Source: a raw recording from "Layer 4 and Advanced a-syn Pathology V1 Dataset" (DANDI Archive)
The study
Alpha-synuclein preformed fibrils, which seed Lewy-like aggregates, were injected into mouse primary visual cortex (V1). Neuronal calcium was then imaged in vivo, in layer 4 at 3-6 months and at an advanced stage of pathology at 11-13 months.

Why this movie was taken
It is one of many runs collected to follow activity at the advanced stage. It shows live Thy1-jRGECO1a mouse 1222 in a spontaneous activity run (spont03), 12 months after injection; whether this mouse received fibrils or was a control is not stated. Two-photon imaging shows jRGECO1a, a red calcium indicator in excitatory neurons that brightens when they fire; it does not label aggregates. Left: fluorescence, fixed contrast. Right: same field, dF/F against each pixel's 30th percentile in this clip, 0% black to +59% white; speckle is noise and embossed edges are tissue motion. The clip is raw frames 44-643 of 3000 at 10 Hz, 4 averaged per frame (0.4 s), 0-59.6 s. Averaging plus temporal and spatial smoothing blur fast or small events. Frames were rigidly aligned (largest shift 2 px); bleaching was not corrected. Spatial scale and imaging depth are not given; the view may be rotated or mirrored.

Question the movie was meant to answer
What spontaneous calcium activity occurs in this V1 field, where and when?

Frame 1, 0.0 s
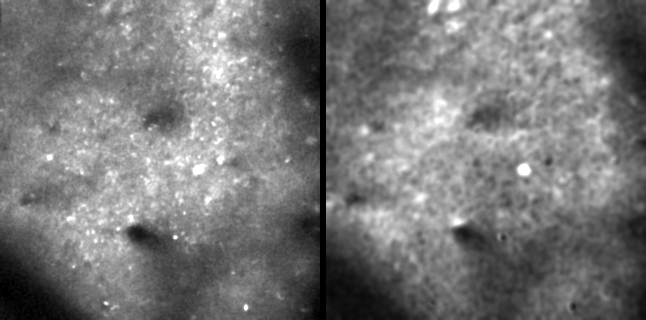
This is a patch of living mouse visual cortex, where excitatory neurons carry jRGECO1a. When they spike, voltage-gated channels admit calcium, the indicator brightens, and the signal then decays as calcium is pumped out. Between the cell bodies lies neuropil, a felt of dendrites and axons whose pooled calcium follows population activity. The unlabelled dark gaps and bands are probably blood vessels or their shadows. Small bright grains in raw fluorescence could be neurites cut in cross-section, but jRGECO1a is known to accumulate in lysosomes and old neurons hold autofluorescent lipofuscin, so brightness alone does not mean firing. The run asks what this network does without a programmed stimulus, a year after injection; group is unstated and aggregates are invisible here.

The clip opens with the network apparently active. Neuropil sits above its own baseline across most of the tissue but little in the dark regions, as expected from shared synaptic and spiking activity, although uncorrected bleaching could raise early frames too. One compact, soma-sized source right of and below the central dark gap is far above baseline, probably a neuron that has just fired a burst, and a close pair at the upper edge is similarly raised. Whether these signals decay will test that reading.

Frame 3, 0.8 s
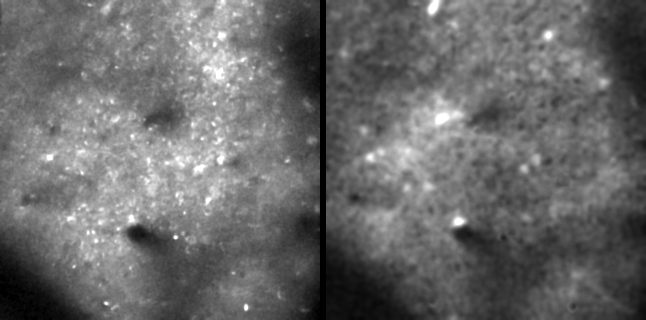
The strongest source is clearing its calcium: the compact cell near the central gap falls from far above baseline to only slightly above it within 0.8 s, and its raw fluorescence dims too. That supports a burst that has ended, since in other Thy1-jRGECO1a mice V1 responses halve within about 0.2 s [PMC6181368], which the averaging here would stretch. A fainter neighbour becomes visible beside it at the end. One member of the upper-edge pair also fades while the other stays raised.

Activity is meanwhile shifting to other cells. A source just left of the central gap climbs steadily, with a short extension that may be a proximal dendrite or a second cell touching it, and a small source in the upper right stays bright and strengthens slightly. The neuropil dims broadly but stays higher around the rising left-hand source, suggesting the shared input is waning unevenly. Such opposite changes are hard to explain by bleaching. The bright rim on the lower gap is less certain, because slight tissue movement at a vessel-like edge could produce it.

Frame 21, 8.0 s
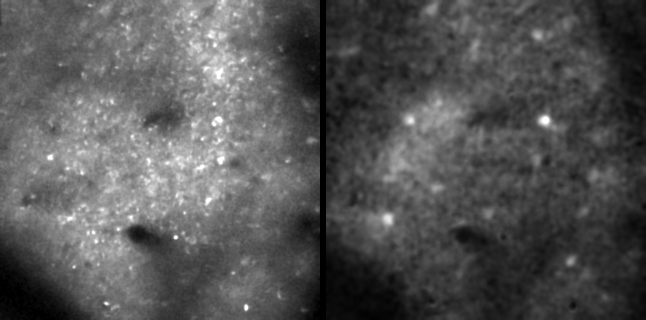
The neurons take turns firing while the neuropil left of the central gap stays brighter than its surroundings. That patch surges at about 1.6 s, with several compact sources lit within it, then settles to an excess it keeps through 8.0 s. The surge probably reflects recurrent or incoming drive shared by its dendrites and axons; the steady excess could be sustained local activity or a local difference in reference level. The slow, field-wide dimming may also include bleaching.

Individual cells turn over faster. The source left of the gap has faded by 2.0 s, when a close neighbour is bright, and rises again at 4.4–5.6 s with a second cell directly beside it. An upper-right neuron is active over the same period, from about 3.2 to 6 s and strongest near 4.8 s. The raised upper-edge source lasts past 3 s before fading, suggesting repeated or sustained firing rather than one brief burst. A lower-left cell becomes active by 6.8 s and is declining at 8.0 s, as a cell right of the gap brightens, also in raw fluorescence. This looks like sparse, staggered firing, not one synchronous event. The lower gap's rim signal disappears and weakly returns, leaving motion or activity possible.

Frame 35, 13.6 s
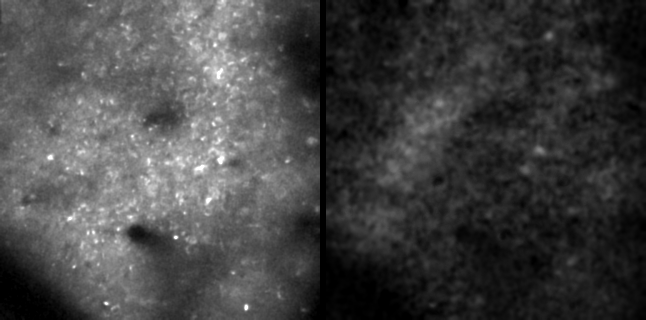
The network passes through two shared rises in activity and then falls into its lowest state so far. Neuropil strengthens across the whole field from about 9 to 10.8 s, with no special emphasis on the patch left of the central gap, and drops by 11.6 s. A second rise at 12.4 s does favour that patch and the tissue toward the upper left. Neuropil then loses about 9% of its raw fluorescence in 1.2 s and is low almost everywhere at 13.6 s, with the patch still standing out as a faint oblique band. Bleaching cannot explain the rises or so abrupt a fall, and the bright stable grains barely change through it, so lost focus or light is unlikely. Synaptic drive probably waxes and wanes across the field, as cortical activity does with arousal in other work.

Different cells fire around the rises. The cell right of the gap is back near baseline by 8.8 s, so its event was brief. One at the patch's lower-left end is bright at 8.8 s, another above and right of the lower gap at 10.0 s, and one below and right of the central gap at 10.8 s. This last cell fades, then is weakly visible at 13.6 s, so sparse firing may persist through the lull.

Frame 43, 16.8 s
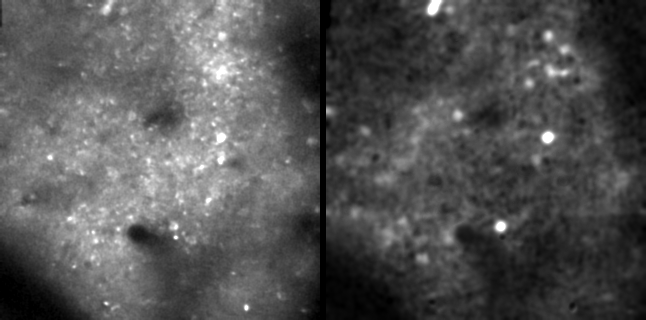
The lull ends as the neuropil partly recovers by 14.4 s together with a few cells, sags by 15.2 s, and rises again to 16.8 s with a larger group. An upper-right neuron is the strongest of the first cells: it brightens at 14.0 s, peaks at 14.4 s and stays raised to 16.8 s. Two others flank the top of the central gap at 14.4 s. Below and right of the gap, one cell brightens at 14.0 s and fades by 14.8 s, and a neighbour peaks at 15.2 s, at the same site as the neuron that was so bright when the clip opened. A cell right of the gap then rises from moderate at 15.6 s to very bright by 16.4 s and stays bright, as a group forms in the upper right.

Dark patches beside bright sources, a step across the lower field and altered raw grain from 15.6 s show some brain movement, perhaps including a change in focus. The elongated upper-edge source, abruptly bright at 15.6 s and then steady, could have moved into view. The cell beside the lower gap is stronger evidence of a burst: it jumps from faint to very bright between 16.4 and 16.8 s while most nearby structure changes little. Arousal or body movement could cause both firing and displacement, but behaviour is not shown.

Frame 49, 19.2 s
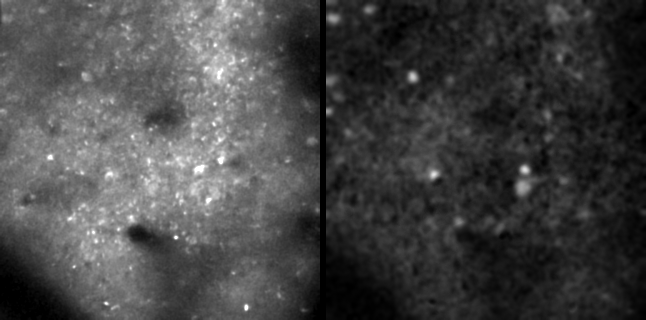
The group active at 16.8 s clears its calcium and a different set of neurons takes over, so firing passes between cells as the shared drive wanes. The cell right of the central gap stays bright until 17.2 s and falls through 17.6–18.0 s. The cell beside the lower gap peaks around 17.2 s and is almost gone by 18.4 s, which strengthens the reading of a burst followed by calcium clearance. The upper-right group and the upper-edge source also fade, but a return from tissue displacement could contribute, as the step across the lower field disappears too.

The neuron below and right of the central gap that fired at 0.0 and 15.2 s fires again, rising from 17.6 s, staying bright through 18.8 s and then declining. Two other sources are active with it: a cell above and left of the lower gap, peaking at 18.8 s, and one at the left edge at 18.8–19.2 s, so they may share an input. A broader source just beneath the first neuron strengthens by 19.2 s, perhaps a larger soma or one slightly out of focus, and one toward the upper left is rising. The oblique neuropil band left of the central gap persists to 18.4 s, then dims, so these cells fire with little local population activity around them.

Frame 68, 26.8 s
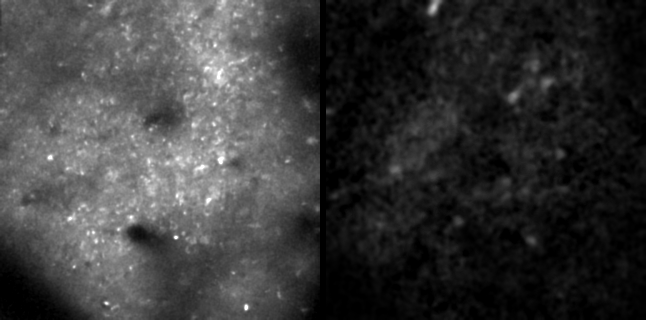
Firing keeps passing between cells while the shared drive stays low, apart from a modest field-wide rise at 23.2–23.6 s. The neurons bright at 19.2 s have largely cleared their calcium by 20.4 s, when a cell farther right of the central gap is strongly active. It is quiet by 21.6 s, and its site then sits below baseline at 24.4–25.6 s, probably because this neuron is active often enough elsewhere in the clip to raise its 30th-percentile reference.

A far-right cell and a compact source on the lower gap's rim brighten with that neuropil rise and are still bright at 24.4 s, after it has waned. The rim source's sustained signal and fading make a neuron there more likely than motion alone. By 25.6 s, two cells flanking the top of the central gap take over; only the right one remains visible at 26.8 s.

The left-hand neuropil patch stands out faintly at 21.6 and 26.8 s against dim surroundings, suggesting weak local recurrent or incoming drive. The upper-edge and upper-right sources recur together at 26.8 s, as around 16 s, so common input or a repeated focus shift could reveal them.

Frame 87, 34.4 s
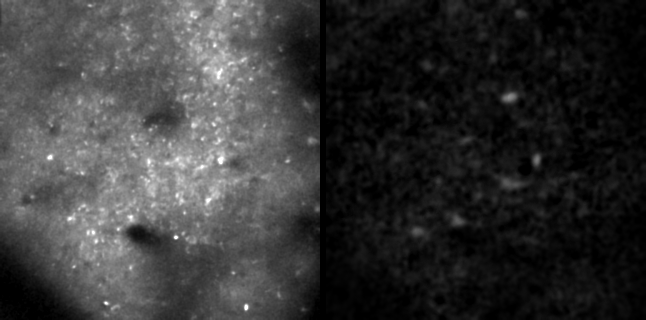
The network alternates between brief shared rises and near-silence, with some neurons joining for the first time and others returning. Neuropil strengthens across much of the field at 27.6–28.0 s, with compact sources lit in the left-hand patch, then drops to a lull at 30.4–30.8 s. It returns broadly at 32.0 s, collapses by 33.2 s and is starting up again at 34.4 s, so shared drive probably waxes and wanes every few seconds.

Below and right of the central gap, one cell is bright at 28.0 s and a close neighbour is brighter at 29.2 s; both are quiet by 30.4 s. At 32.0 s neurons in the left patch and just below the gap light up, the patch one being the same left-hand cell that fired at 25.6 s. At 33.2 s a cell on the gap's right side is active, brighter in raw fluorescence too, and the neighbour from 29.2 s fires again. By 34.4 s the cell above the gap's right side, seen at 25.6 s, has also returned. Firing again outlasts the population rise.

The upper-edge source persists through 29.2 s as the upper-right group fades, and stays dark when upper-right sources return at 32.0 s. This weakens my earlier suggestion that a common cause reveals them together. One site below and right of the gap stays below its reference; it is where the neuron of 0.0, 15.2 and 19.2 s fired, which has gone silent.

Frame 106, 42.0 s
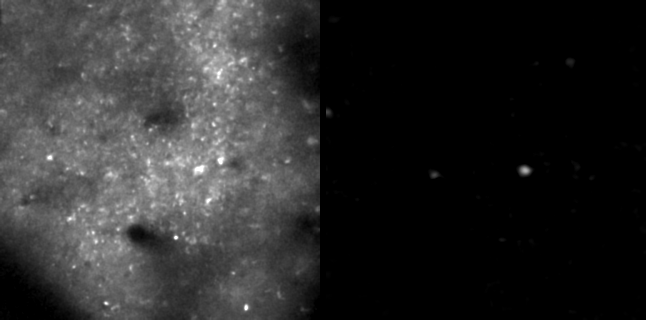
The network cycles through lulls and shared rises, including one of the largest of the clip. At 35.6 s the field is almost silent. A small neuropil rise at 36.4 s accompanies scattered cells above the central gap and around the lower one. At 38.0–38.4 s neuropil is raised across the field, and an upper-right neuron, one above the lower gap and one below it are strongly active, two or more visibly in raw fluorescence. Neuropil then loses about 10% of its raw fluorescence within 1.2 s, too fast for bleaching, while the stable grains hold their brightness, so it is not lost focus or light.

A smaller rise follows at 40.0–40.4 s, with one cell below and right of the central gap bursting at the same moment and still raised at 40.8 s. By 41.2–42.0 s the neuropil is in another trough. It looks almost black mainly because the slow decline since the start, about a quarter in raw fluorescence, has taken it below its reference, so it need not be a deeper silence.

At 42.0 s that cell is quiet and its neighbour fires, with faint companions left of it and at the left edge. The neighbour occupies the spot that sat below reference at 34.4 s and that fired at 0.0, 15.2 and 19.2 s, supporting the reading of a recurrently active cell that had paused.

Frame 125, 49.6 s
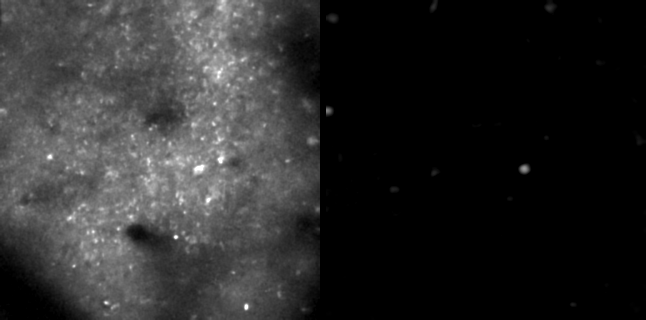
Shared activity returns three times and takes different routes through the tissue. By 43.2 s the neuron bright at 42.0 s has cleared its calcium, while a close neighbour and a cell right of the lower gap are active, the latter also in raw fluorescence. Neuropil rises broadly at 43.6 s and loses about 10% of its raw fluorescence by 44.8 s. Against the slowly falling baseline this rise is as large as most earlier ones; it looks faint because the reference is now too high.

At 46.4–47.2 s a local event lights an oblique band of neuropil, running from the left-hand patch past the top of the central gap to the upper right. Two cells at its lower end, one near its upper-right end and the upper-edge source are active with it, as expected if a strip of neurons and processes shares an input. By 47.6 s the band is gone and a cell farther right of the central gap bursts. Neuropil on the right and below follows at 48.0–48.8 s while the left stays low, so drive has moved to the other side. The raw grain shifts slightly near 48–49 s, partly as near 16.8 s, so displacement may help reveal the upper-edge source.

The neuron from 42.0 s, briefly raised at 46.4 s, fires again by 49.6 s with the same left-hand and left-edge companions, the third such grouping after 18.8 and 42.0 s. The grain pattern at 49.6 s does not match that at 42.0 s, so a recurring co-active set is more likely than a repeated focus shift.

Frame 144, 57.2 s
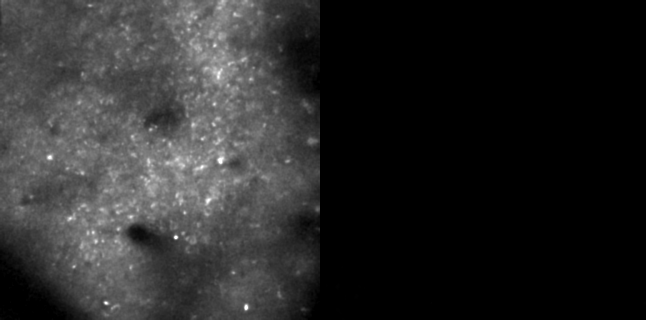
The network passes through two field-wide activations and then collapses. The neuron firing at 49.6 s stays raised at 50.8 s and is quiet by 52.0 s. Its left-hand companions fall silent first, while the field is still dark, which further weakens the idea that a focus shift alone revealed them.

Neuropil rises at 51.2–52.0 s, most toward the top of the field, as a cell left of the lower gap fires, also in raw fluorescence. It then subsides by 53.6–54.0 s. A second, larger rise builds from 54.4 s to a peak at 55.6–56.0 s across all parts of the field. Against the local baseline it is among the strongest of the clip, although the display shows it only faintly because slow dimming has carried the tissue below its reference. Two neighbouring neurons well to the right of the central gap lead at 54.8 s, with another source near the lower edge. By 56.0 s these are fading, and a close neighbour of the 49.6 s cell and two upper-right cells take over, one of them the upper-right neuron active near 4.8 and 14.4 s.

By 57.2 s neuropil has lost about 12% of its raw fluorescence, and no cell exceeds its reference. The stable grains change by only a few percent, so lost drive and calcium clearance explain most of this drop better than bleaching, focus or illumination. The near-black field overstates the silence.

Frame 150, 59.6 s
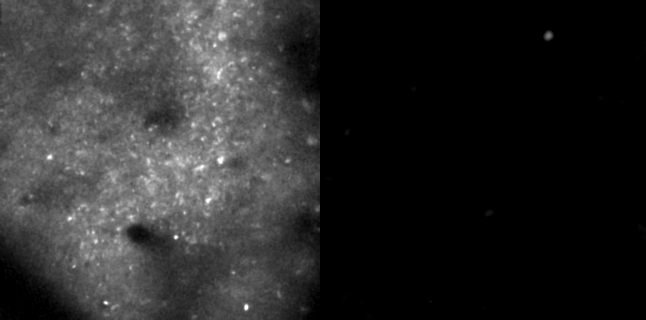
Individual neurons resume firing in turn while shared drive stays low. By 58.0 s a neuron well to the right of the central gap is active, also in raw fluorescence, with a weaker source below it and a slight neuropil recovery, a few percent, mainly on the left and below. The neuron declines by 58.4 s, as expected when calcium is cleared. A cell below and right of the gap rises weakly by 58.8 s and fades. A compact upper-right soma then goes from faint at 58.8 s to the strongest signal at 59.2 s and is still bright at 59.6 s. It is at the same site as one of the two upper-right cells active at 56.0 s, so this neuron fires repeatedly. Surrounding grains hold their places as it brightens in raw fluorescence, so a burst is more likely than movement into view.

Most neuropil stays below its reference, which was set while the tissue was brighter, so this alone does not show silence. Apart from the slight recovery at 58.0 s, though, the raw neuropil stays low and flat. The stable grain pattern makes gross focus loss a poor explanation, leaving low drive on top of slow dimming, probably bleaching, more likely. The clip thus ends with sparse, staggered firing and little population activity, which by itself cannot be attributed to alpha-synuclein pathology.

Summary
In this patch of mouse V1, spiking admits calcium into excitatory neurons and jRGECO1a brightens; the signal falls as calcium is cleared. Neuropil, the mesh of dendrites and axons, reports pooled activity. At 0.0 s the neuropil was raised across most of the tissue and one neuron below and right of the central gap was strongly active. Shared activity then rose and fell every few seconds to the end, with rises near 9.6–10.4, 12.4, 16.8, 23.6, 27.6, 32.0, 34.8, 38.0, 40.0, 43.6, 46.8, 48.4, 51.6 and 55.6 s and falls of about 9–12% within 1–2 s at the sharpest. They did not weaken: those at 38.0 and 55.6 s were the largest after the opening. Most covered the field, but at 46.8 s a rise ran as an oblique band from the left-hand patch to the upper right, and at 48.4 s one covered the right and lower side. Individual neurons fired in turn, during rises and lulls, usually fading within one to a few seconds, and several returned. A smooth decline, about a quarter of neuropil fluorescence over the clip, underlies all this and makes the late field look almost black. Bright stable grains fell far less, so dimmer light is not the cause; bleaching of the responsive indicator or slowly falling activity could be. Synaptic drive probably caused the fast waxing and waning. Tissue movement was clearest near 16 s.

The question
The movie answers this partly. Spontaneous activity consists of sparse, staggered somatic events plus brief shared neuropil rises throughout the minute. Events recur below and right of the central gap (one site at 0.0, 15.2, 18.8, 42.0 and 49.6 s), farther right of it (20.4, 48.0 and 54.8 s), around the lower gap (16.8 and 38.0 s) and in the upper right (one soma near 4.8, 14.4, 55.6 and 59.2 s). The patch left of the gap is brighter than its surroundings, most clearly in the first 20 s. Where and roughly when the larger events occur is clear. Spike counts, fast or weak events, the true long-term trend and the cause are not: averaging, the fixed reference and movement limit them. Without stated group or visible aggregates, nothing here can be attributed to pathology.

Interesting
First, the neuron below and right of the central gap fires with the same two companions, one above and left of the lower gap and one at the left edge, at about 18.8, 42.0 and 49.6 s. Their traces co-vary more than time-shifted copies do, also after removing neuropil and measured movement. It also fires without the full set, for example at 0.0 s. Recurring ensembles occur in spontaneous activity of visual cortex in other mice [PMC8376248]. The repeated firing is fairly secure; the ensemble is tentative, with three occurrences picked out by eye and one companion at the frame edge. Test co-activity against time-shuffled traces from all 3000 frames, with motion regressed out.

Second, neuropil rises can be local. The oblique band at 46.4–47.2 s lights with cells along it, then activity appears on the opposite side within about 1.5 s. It could be a strip sharing an input, or a travelling wave. The band is clear; the link to the second event is a guess. Imaging a wider field faster, with pupil and running recorded, would test it.

Third, single neurons still fire in neuropil troughs (42.0, 49.6 and 59.6 s), so they may be weakly coupled to the population. I am moderately sure, because the troughs remain after allowing for the slow decline. Measure population coupling over the whole run, after correcting that decline, in fibril and control mice.

Fourth, several compact grains, such as those beside the lower gap and near the lower edge, stay bright in raw fluorescence while cells come and go. They may be lysosomes filled with indicator that no longer responds, as reported for jRGECO1a [PMC4846379], or lipofuscin. Their steadiness is clear; their identity is a guess. Spectral imaging and LAMP1 staining, with phospho-synuclein staining for any overlap, would test it.

